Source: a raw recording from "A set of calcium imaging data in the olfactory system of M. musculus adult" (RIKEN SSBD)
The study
In vivo two-photon GCaMP imaging at several levels of the adult mouse olfactory system, comparing activity during nasal airflow (natural breathing, artificial sniffing or continuous flow) and during odors at several dilutions.

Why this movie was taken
It is a blank (no-odor) trial, inferred from the file name, in a concentration series that also includes amyl acetate and ethyl hexanoate. The mouse is tracheotomized, with artificial sniffing at one cycle per 0.6 s (inferred). GCaMP3 reports calcium in olfactory bulb mitral/tufted cells, probably dendrites in glomeruli (inferred). Both panels show the same 509 x 24 µm strip. Top: fluorescence in gray, lightly smoothed. Bottom: dF/F against the mean of 48-53 s, blurred by 4 µm; black no change, red +30%, yellow +80%, white +150% or more, blue -25%, cyan -50%. There are 207 frames, 0.106 s apart, each the mean of 3 scans, covering 48.0-69.8 s of a 73 s recording. Stimulus times are not recorded; odor onset in the matching odor trials is inferred at about 55 s. Motion and bleaching are not corrected and detector offset is not subtracted, so drift can look like signal.

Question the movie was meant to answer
How does calcium signal in this strip behave over time during artificial sniffing without odor?

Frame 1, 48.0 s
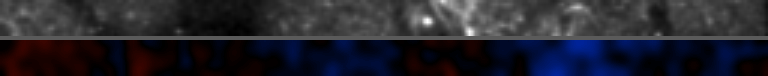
This strip of olfactory bulb probably crosses several glomeruli, where sensory axons carrying the same odorant receptor excite the apical dendrites of mitral and tufted cells. Calcium enters those dendrites during synaptic excitation and spiking, and GCaMP3 reports it with a lag of a few hundred milliseconds. Periglomerular and short-axon cells, mostly inhibitory, shape that excitation. From other work, airflow alone can drive this circuit in a sniff-locked way, at least partly because olfactory sensory neurons are mechanosensitive [PMC7378796]. In this tracheotomized mouse the pump rather than the lungs sets nasal airflow, so a blank trial asks what sniffing evokes without added odor.

The dendrites are at baseline but not silent or uniform. Fine-textured neuropil, probably dendritic tufts, fills much of the strip, interrupted by dim gaps that could be vessels or unlabelled tissue; a compact bright spot and thin bright processes may be a soma and dendrites. The field around a curved process, about 70 µm wide and so close to the typical mouse glomerulus [PMC12686850], sits about 10% below its own 48–53 s mean, while tissue at the far end is about 4% above its mean. Neighbouring glomeruli may therefore be at different points of a sniff-locked or slower rhythm, though small movement could contribute, and one frame cannot separate these.

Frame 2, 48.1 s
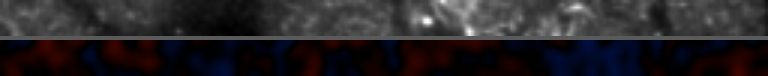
The dip in the glomerulus-sized patch is already shrinking: its dendrites move from about 9% below their mean to about 3% below within 0.1 s, and the side facing the bright processes is back at baseline. Dendritic calcium can rise this fast when receptor axons release glutamate and the tufts depolarize, and GCaMP3 could report the early part of such a rise. A new sniff could therefore be starting to excite this glomerulus, since one 0.6 s cycle spans between five and six frames.

The mid-strip neuropil rises in the same frame, from about 3% below its mean to its mean over some 80 µm, while the far end stays about 3% above its own. These shifts are small, but they exceed the roughly 1% frame-to-frame noise of such an area and cover glomerulus-sized stretches, as expected if one airflow pulse reaches several glomeruli. Slight tissue movement could do the same; a sniff-driven cause would need the rise to recur about every 0.6 s.

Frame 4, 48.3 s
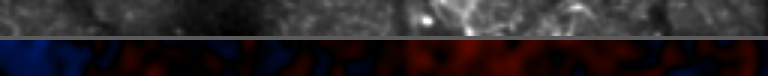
The mitral/tufted dendrites in the glomerulus-sized patch keep gaining calcium: within 0.1 s they go from about 3% below their mean to about 4% above it, then hold or ease a little. Neuropil around the bright processes and compact spot rises with them, to about 6% above its mean and 10% in places. The climb from trough to plateau takes 0.2–0.3 s, about half a sniff cycle, as expected if airflow were exciting receptor axons that feed several neighbouring glomeruli. This makes noise alone a weaker explanation for the patch's recovery.

Meanwhile, tissue at the end farthest from the bright processes falls stepwise from about 3% above its mean to about 5% below, over some 50 µm. That glomerulus may be in a falling phase, perhaps with local inhibition. However, a thin process there also dims, so tissue moving through the focal plane could lower one region while raising another. Repetition near 48.6–48.9 s would favour sniff-locking, though pump-driven movement could repeat too.

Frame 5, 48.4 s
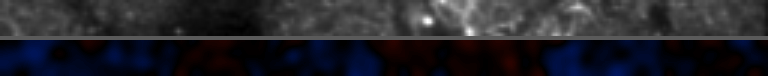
The dendrites have turned into the falling phase of the sniff rhythm. The field around the bright processes drops from about 6% above its mean to 2% above within 0.1 s, and the curved-process field beyond it crosses from about 3% above to 4% below. Each drop is several times the roughly 1% frame-to-frame noise of an area this size, so shot noise alone is a poor explanation.

Calcium clearance is fast enough to account for it. In cortical pyramidal cells GCaMP3 signals fall by half in about 0.2 s after a short burst of spikes [PMC3465963], so tufts left without receptor input for part of each sniff could dim within a frame or two. A small shift in depth could also contribute; the bright process itself stays in place, arguing against much sideways movement. The far end stays about 4% low and more patchy, so it is not falling in step with the other fields. If airflow sets this rhythm, the patch should reach its next trough about 0.6 s after the one at 48.0 s.

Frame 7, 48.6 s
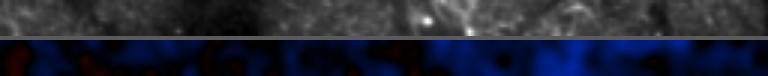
The mitral/tufted dendrites from the bright processes to the curved process and just beyond keep losing signal, and the drop now spans more than one glomerulus. At 48.5 s most of the strip dips together; 0.1 s later mid-strip neuropil is back to about 2% below its mean, while the bright-process field stays about 6% low and the curved-process field about 10% low, deepest at about 15%. A small patch at the far end has recovered to its mean or slightly above.

The low point comes 0.6 s after the first trough, one full sniff cycle, as expected if calcium is clearing between airflow-driven inputs, perhaps helped by inhibition. The processes hold their sideways positions while the curved one dims slightly. That dimming would follow from lower calcium in it, but pump-linked movement in depth could look the same. A rise by about 48.8–48.9 s would support a sniff-period rhythm, not its cause.

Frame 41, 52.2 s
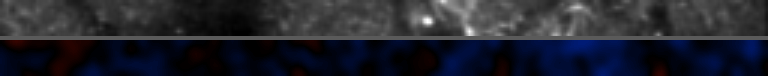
The dendritic field around the curved process goes through a full rise and fall about every 0.6 s, with peaks growing from about 5% above its mean at 49–50 s to about 10% at 50.6–51.9 s and little lasting change in calcium. In the last cycle it climbs from about 7% below its mean at 51.6 s to 10% above at 51.8–51.9 s, over 15% in its brightest parts, and is 6% below by 52.2 s. The swing extends past one glomerulus and is weaker mid-strip, and it fits airflow-driven receptor input arriving once per cycle.

The far end runs in opposition, reaching about 6% below its mean as the curved process peaks. The reversal occurs across the dim gap that borders the far end: tissue just inside rises with the curved process. A phase that changes at a tissue boundary suggests separate glomeruli with different sniff phases. The fall in 0.2–0.3 s is within reach of GCaMP3, and sideways movement locked to the pump is under 0.1 µm. Movement in depth cannot be excluded, because the fine texture changes slightly between peak and trough.

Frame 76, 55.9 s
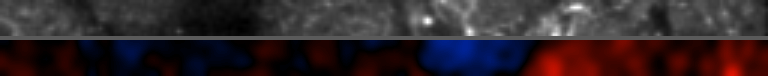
The mitral/tufted fields stop sharing one level: the field around the bright processes runs low, then the curved-process field and tissue beyond it rise abruptly. From about 53.3 s some 60 µm around the bright processes averages 3–5% below its mean, still returning near it in most sniffs; through the cycle before 55.9 s it stays 5–9% below. Its edge at the compact spot is fairly sharp and neighbours do not share the drop, so bleaching is a poor explanation. Less receptor input, more periglomerular inhibition or a slow depth change could each lower it.

At 55.9 s the curved-process field goes from about 4% below its mean to 12% above in one frame, over 20% in places, and tissue beyond it to about 9%: the largest one-frame gains so far. The rise stops at the bright-process field, so it respects a boundary between fields. Such speed does not require movement, since odors raise GCaMP3 in this strip by more than 30% of baseline per frame. The far end keeps its opposed rhythm, peaking about 10% above its mean at 55.7 s. Stimulus times are missing, but the bright-process dip begins well before the inferred odor time.

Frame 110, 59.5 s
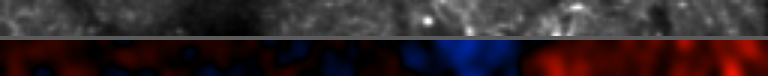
The dendrites around and beyond the curved process go through a transient rise on top of the sniff rhythm. The curved-process field reaches about 21% above its mean at 56.0 s, up to 33% in places, and its sniff peaks then shrink to about 20% at 56.7 s and 13–14% at 59.0–59.5 s. Tissue beyond it responds more slowly, peaking about 18% above its mean at 57.8 s and staying above its mean even in the troughs. Receptor axons may be delivering more excitation to these glomeruli with each sniff, from residual odor or a change in the air, followed by adaptation; depth drift could add to it.

The rise is local. The field around the bright processes does not join it: it still swings between about 8% below its mean and slightly above. The far end, which had been climbing gradually for several seconds, now averages 5–8% above its mean, still opposite to the curved process (about 10% at 59.3–59.4 s, as that field falls to its mean). Bleaching cannot produce these gains, and a uniform shift in focus would not be expected to spare one field between two that rise.

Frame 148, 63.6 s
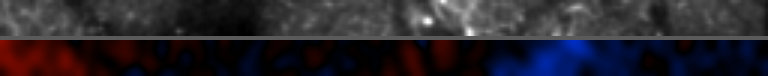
The transient in the curved-process field dies away, and the field around the bright processes then rises. Sniff peaks in the curved-process field fall from about 13% above its mean at 59.6 s to 9% at 60.8 s and 3% at 61.4 s, and tissue beyond it is back at its mean by 61.8 s. At about 62.1 s the bright-process field climbs out of several seconds averaging about 5% below its mean. It then averages about 5% above, peaking 11–12% at 62.7 and 63.3 s and returning to its mean at 63.6 s. Meanwhile the curved-process field only reaches 3% above its mean at 63.2 s and falls to about 10% below at 63.6 s.

Because neighbouring fields shift in opposite directions and one gains signal, bleaching or a bulb-wide change in excitability cannot explain the exchange. Altered receptor input or release from periglomerular inhibition could, but so could a small tilt or depth drift. The rhythm persists throughout: the far end peaks at 14% at 62.9 s and is lowest at 63.2–63.3 s, when the patch just inside it peaks at about 11%. The far end's rhythm therefore stops at a local boundary, perhaps glomerular.

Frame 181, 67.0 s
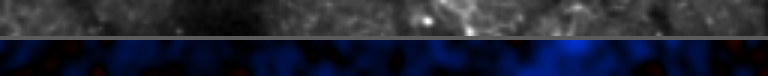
The mitral/tufted dendrites around the bright processes gradually lose their GCaMP3 excess. Their sniff peaks fall from about 8% above their mean at 64.5 s to 5% at 65.7 s and 1% at 66.8 s, and by 67.0 s they are 4% below. The far end also shifts down, its cycle peaks falling from about 6% above its mean at 64.7 s to 1–3% after 66 s. The curved-process field averages about 4% below its mean, apart from one peak above it near 66.2 s; it is back at its mean at 66.7–66.8 s and about 10% below by 67.0 s.

The pump-period rhythm persists. Mid-strip tufts rise with the curved process as they have throughout, from about 4% below their mean to 4% above at 66.5–66.7 s, while the far end falls. Airflow-driven receptor input could recruit these fields together, and their drops of about 5% per frame are not too fast for GCaMP3. The bright-process excess was therefore temporary: a wave of a few seconds rather than a new level. Waning receptor input, returning inhibition or depth drift could explain its loss, and bleaching may add to the decline.

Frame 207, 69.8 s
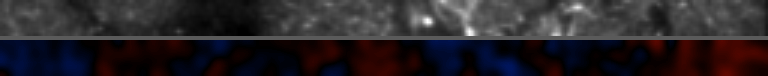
The mitral/tufted dendrites end the recording still cycling with the pump, without a sustained rise over the last seconds. The curved-process field leaves its mean at 69.2–69.3 s, falls about 11% below by 69.6 s and is almost back by 69.8 s, while the far end moves the other way, only 2–3% above its mean in that trough and 4% below at the end. The far end's swing is now about half its size at 56–59 s. Mid-strip tufts and tissue beyond the curved process recover by 69.7 s, but the field around the bright processes stays low about one frame longer. Airflow-driven input could reach glomeruli at different phases, and mitral and tufted cells themselves lock to different parts of the sniff [PMC7378796].

Tissue beyond the curved process reaches about 6% above its mean at the end, so signal is not being lost evenly across the strip. The curved-process field still only reaches its mean at its peaks and averages about 5% below. It ends equally low in ethyl hexanoate trials of the same strip, where it shows no clear odor response, so slow focal drift or local bleaching is a simpler explanation than lasting inhibition.

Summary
Olfactory bulb mitral and tufted cells receive glomerular input from receptor axons, which airflow and odor can both excite [PMC7378796], while periglomerular cells shape that input. Here the dendrites rise and fall every 0.6 s throughout, matching the inferred pump rate. The swing is strongest in the curved-process field, about 6–9% either side of its running level, and weaker elsewhere; the far end runs nearly opposite (51.8–52.2, 62.9–63.6, 68.9–69.8 s).

Slower changes ride on the rhythm. At 55.9–56.0 s the curved-process field jumps from about 4% below its mean to 21% above within two frames, together with tissue beyond it (peak 18% at 57.8 s). Averaged over sniffs these fields sit 8–10% up, then decline to their mean by about 61.5 s. The field around the bright processes does not join: it runs low from about 53.3 s, then steps up at 62.1 s to about 5% above its mean until about 65.5 s. The far end rises and falls gradually between about 53 and 65 s. From 62.5 s the curved-process field averages about 4–5% below its mean, with troughs near 10–14% below.

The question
Partly answered. Without added odor the signal is not flat: it shows a pump-period rhythm from start to end, opposed phases in different fields, and a local transient at about 55.9–61.5 s. This transient falls in the window of the odor responses in other trials of the series (about 55–61.5 s), but starts roughly 1 s later than their first rises and is about a tenth as large in the tissue beyond the curved process. The same fields respond to amyl acetate. Yet the bright-process field, which rises by roughly 60% in the amyl acetate trials checked, does not rise here, so the transient is not simply a weaker copy of that response. The ethyl hexanoate trials show no comparable transient in these fields, so a valve or flow change common to all trials is also unlikely. Stimulus times are missing and the blank is itself inferred.

Speed does not decide between calcium and movement: GCaMP3 can halve in about 0.2 s [PMC3465963], and odors in this strip drive faster changes. Pump-locked sideways movement is under 0.1 µm. Movement in depth remains possible, because fine texture changes slightly between peaks and troughs. Detector offset is not subtracted, so the true fractional changes are probably larger.

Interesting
1. The curved-process field and tissue beyond it give a decaying transient in a blank trial. Residual amyl acetate acting on the most sensitive receptors, a change in the air, or a depth shift could explain it. I am confident of the signal change and its extent, not its cause. Repeat blanks before any odor, with logged valves, a photoionization detector and a calcium-insensitive reference dye.

2. The far end opposes the curved process at the pump period, and the phase flips across the dim gap beside it. The opposition recurs in the ethyl hexanoate trials and at amyl acetate 1:2700, though not clearly at 1:900. A flip at a tissue boundary favours glomeruli with different sniff phases over a smooth tilt, without proving it. Vary pump rate, then stop nasal flow while keeping the movement, or block glutamate receptors.

3. The bright-process field is lowered from before the transient and rises as it ends. Lateral inhibition and its release could produce part of this, but the early start and possible focal drift weaken that reading; confidence is low. The late low level of the curved-process field is not evidence of adaptation, because it appears equally in ethyl hexanoate trials where that field shows no clear response. Repeat blanks with z-stacks before and after, and block GABA receptors locally.

